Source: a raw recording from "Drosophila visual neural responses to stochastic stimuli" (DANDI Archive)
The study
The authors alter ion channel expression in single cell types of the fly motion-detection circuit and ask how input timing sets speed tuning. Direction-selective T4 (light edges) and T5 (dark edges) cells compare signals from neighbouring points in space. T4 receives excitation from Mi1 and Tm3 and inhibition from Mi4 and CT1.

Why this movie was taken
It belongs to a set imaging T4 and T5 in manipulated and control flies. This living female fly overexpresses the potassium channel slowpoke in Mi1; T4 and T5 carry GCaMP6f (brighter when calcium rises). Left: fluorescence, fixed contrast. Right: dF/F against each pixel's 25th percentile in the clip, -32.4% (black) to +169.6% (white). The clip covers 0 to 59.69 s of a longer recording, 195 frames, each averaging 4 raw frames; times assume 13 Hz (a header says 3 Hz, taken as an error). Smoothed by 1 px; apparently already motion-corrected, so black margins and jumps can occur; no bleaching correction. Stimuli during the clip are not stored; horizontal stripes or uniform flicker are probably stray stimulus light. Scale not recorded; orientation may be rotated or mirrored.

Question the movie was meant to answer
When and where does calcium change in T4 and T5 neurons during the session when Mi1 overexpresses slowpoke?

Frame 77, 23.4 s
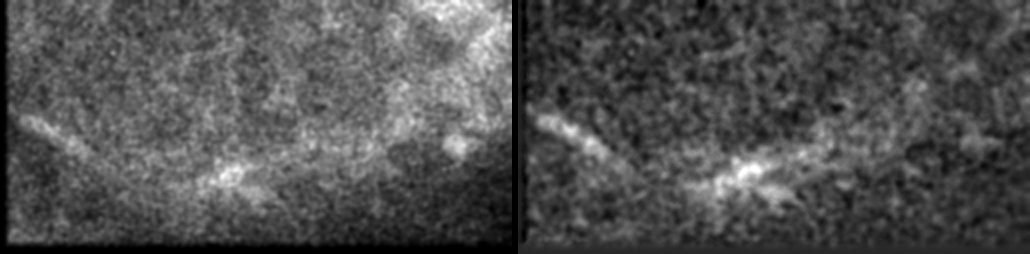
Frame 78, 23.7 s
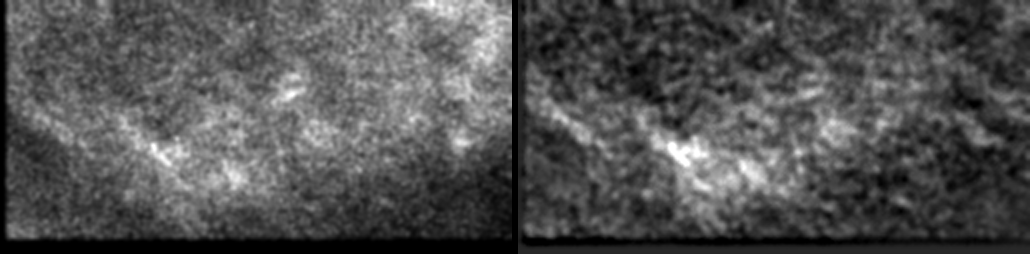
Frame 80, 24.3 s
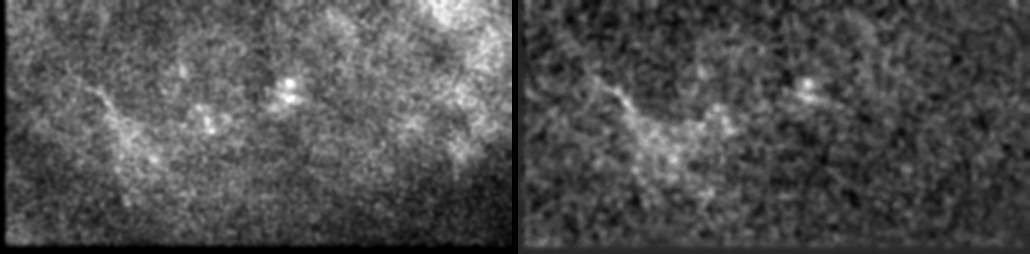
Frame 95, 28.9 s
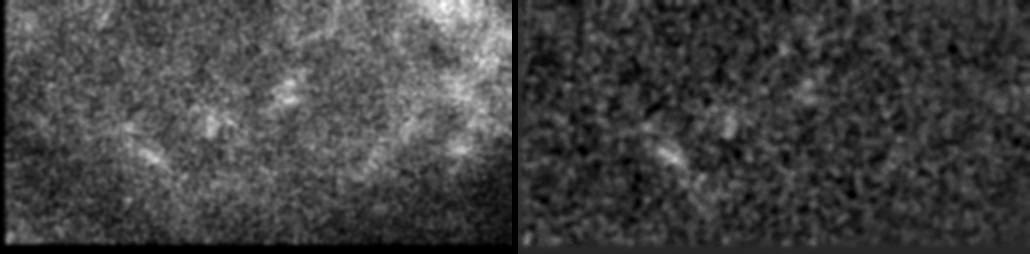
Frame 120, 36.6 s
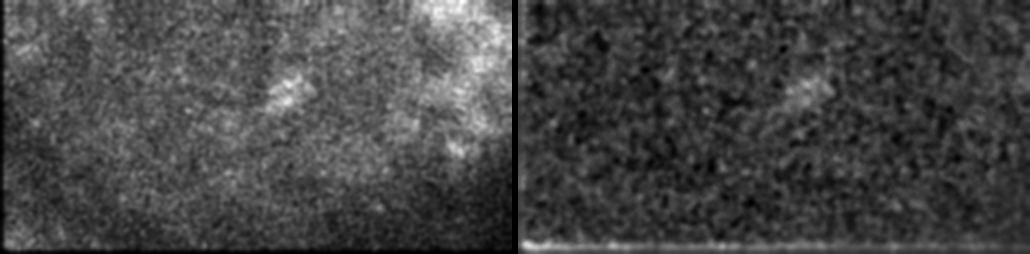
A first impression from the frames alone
Active bands follow repeatable lines and could be lobula plate layers rather than a sweep across the retinotopic map. Frames: at 23.4 s activity hugs the outline of the neuropil, whereas at 46.8 s it runs along an interior oblique line. At 24.3 and 27.1 s two arms meet near the lower edge, and the notes describe a V-shaped band at 34.5 s. Established: T4 and T5 terminals sit in four layers, one per preferred direction. Inference: if outline and interior bands are different layers, the inward and outward waves could reflect a changing motion direction, with layers taking turns, instead of one edge crossing neighbouring receptive fields. The notes considered only the retinotopic reading.

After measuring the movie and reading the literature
Motion waves sweep a map inside direction layers
In this one fly the two bands singled out are mostly one wave of activity that crosses largely the same tissue first one way and later the other, while opposite light-edge sweeps, here and in three other flies, light neighbouring strips, as textbook direction layers predict.

T4 and T5 terminals form four lobula plate layers, one per motion direction, and the lobula plate is a map of visual space (established). A moving edge should make a wave along a layer; reversing it should make a backward wave in another. The first reader proposed layers instead of a wave. Where it could be tested, 4 of 6 movies, both occur.

What could not be tested comes first. No stimulus record, layer marker or repeat trial is available, neither control genotype was usable, and focus change cannot be measured in one plane. Cause, layer identity and cell type are therefore inferred.

The bands exist. But outline at 23.4 s and interior line at 46.8 s are phases of two events that visit both places. In the first, three rim regions rise before four interior ones; in the second, after them: 12 of 12 pairs each time, though one interior region peaks with the rim. Frame 79 resembles 153 and 78 resembles 154 (r=0.78). Layers taking turns would keep each event in its band.

Several measurements weaken this. Smoothed frames from flies with separate strips also match moderately, up to 0.55 for OFF and 0.84 for ON, so matching alone is not decisive. Opposite OFF maps overlap at 0.68, or 0.71 without the bright site, but 0.46 without the two frames of greatest movement. Peak times at shared pixels do not reverse (rho -0.10). The brain moves in both events; in-plane shifts do not imitate the bands, but quiet frames shifted the same way were not available. I put 75% on shared tissue for this pair.

The broader layer idea holds. Opposite ON-type sweeps occupy strips 21-33 pixels apart in 4 of 4 flies, this one included; opposite OFF-type sweeps are 17-29 pixels apart in 3 of 4, this fly being the exception. The strips are displaced rather than exclusive: shared pixels reach chance level or more in two flies. In the three other flies 12 of 12 events sweep along y (|rho| at least 0.91); here the signs agree in 4 of 4 but only one is strong. Background light suggests light then dark edges in 3 of 4 flies.

The OFF overlap in this fly is 1 of 4 and absent in both other flies of its genotype, so slowpoke in Mi1 is an unlikely cause. Movement, an oblique plane near the rim and a mixed tract are plainer.

Averaging four raw frames gives 0.31 s steps and can smear a front, but would not reverse its order. The source paper could not be read. The nearest paper I opened, PMC5047565, already shows direction choosing the sublayer; nothing new in principle remains.

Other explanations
(1) Outline and interior bands are two layers taking turns. Needs each event to stay in its own band. Against: both fire in both events within about 0.6 s. For: direction does choose the strip in ON events (4 of 4 flies), and 2 px-smoothed frames of separated strips still match moderately (best OFF pair r 0.35-0.55, ON 0.58-0.84 in the other flies), so frame matching alone cannot exclude neighbouring layers. About 15% for this pair. 
(2) Sweep without layers. Against: displaced ON strips in 4 of 4 flies. About 5%. 
(3) Movement or focus. Simulated in-plane shifts of 1-3 px give at most 0.20 dF/F and |r| at most 0.03 with frame 79; nine large-shift quiet frames correlate -0.34 to 0.05 with the OFF maps, but all moved the opposite way, and image shift correlates weakly with OFF-likeness (0.32, 0.26). Focus change is untested. About 5% as the cause of the bands, about 35% as a contributor to the overlap. 
(4) The left oblique arm is a neurite tract with mixed subtypes: it resembles the fibre bundles in the mean image and stays active for seconds. About 60% for that arm; untested by marker. 
(5) Loss of layer separation by Mi1 slowpoke. Against: 2 of 2 other Mi1-slo flies separate OFF directions (r -0.28, 0.03); Mi1 serves ON (established). About 3%.

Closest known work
Nearest: PMC5047565 (opened, passages): T4/T5 terminals light up in specific lobula plate sublayers for each cardinal grating direction. Same: direction picks a layer. Differs: gratings, no travelling front. Left as new: nothing in principle; only an example of a front passing in opposite orders in one raw clip. PMC7069908 (opened, passages): review citing Maisak et al. 2013, four subtypes, four layers, T4 ON and T5 OFF; same principle. PMC5582866 (opened, passages): lobula plate is retinotopic; layers 1-4 front-to-back, back-to-front, up, down. PMC13211874 (opened, passages): T4/T5 terminals imaged by layer after C2/C3 block; different question. PMC5737883 (opened, passages): layer 3 upward subtype only.

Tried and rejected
Whole-field traces mixed in stray light; replaced with maps relative to both sides of each event. Row-peak timing was weak for the main fly's OFF events (slope r 0.44 and -0.37, the latter from nearly equal peak frames). Peak-time anticorrelation at pixels shared by both OFF sweeps failed in the main fly (-0.10) but held in three others (-0.77 to -0.92); ON gave +0.30 in the main fly. Shared ON pixels are not rarer than chance in other3 (95 v 57 expected) or other4 (61 v 57), so strips are displaced, not exclusive. A fifth event at frames 190-195 is cut by the clip end, gave inconsistent slopes and was not used. Other5 and other6 have different timing and mixed axes.

Raw-data handling: each frame averages 4 raw frames (0.31 s), so events of 3-6 frames are coarsely timed and a moving front can smear into a V or band; order differences of about 1 frame or more remain. The 25th-percentile baseline was rechecked with pre-event baselines. The 60 s excerpt holds one sweep per condition. A single optical plane mixes tract, rim and layers. None of these would by itself reverse the order.

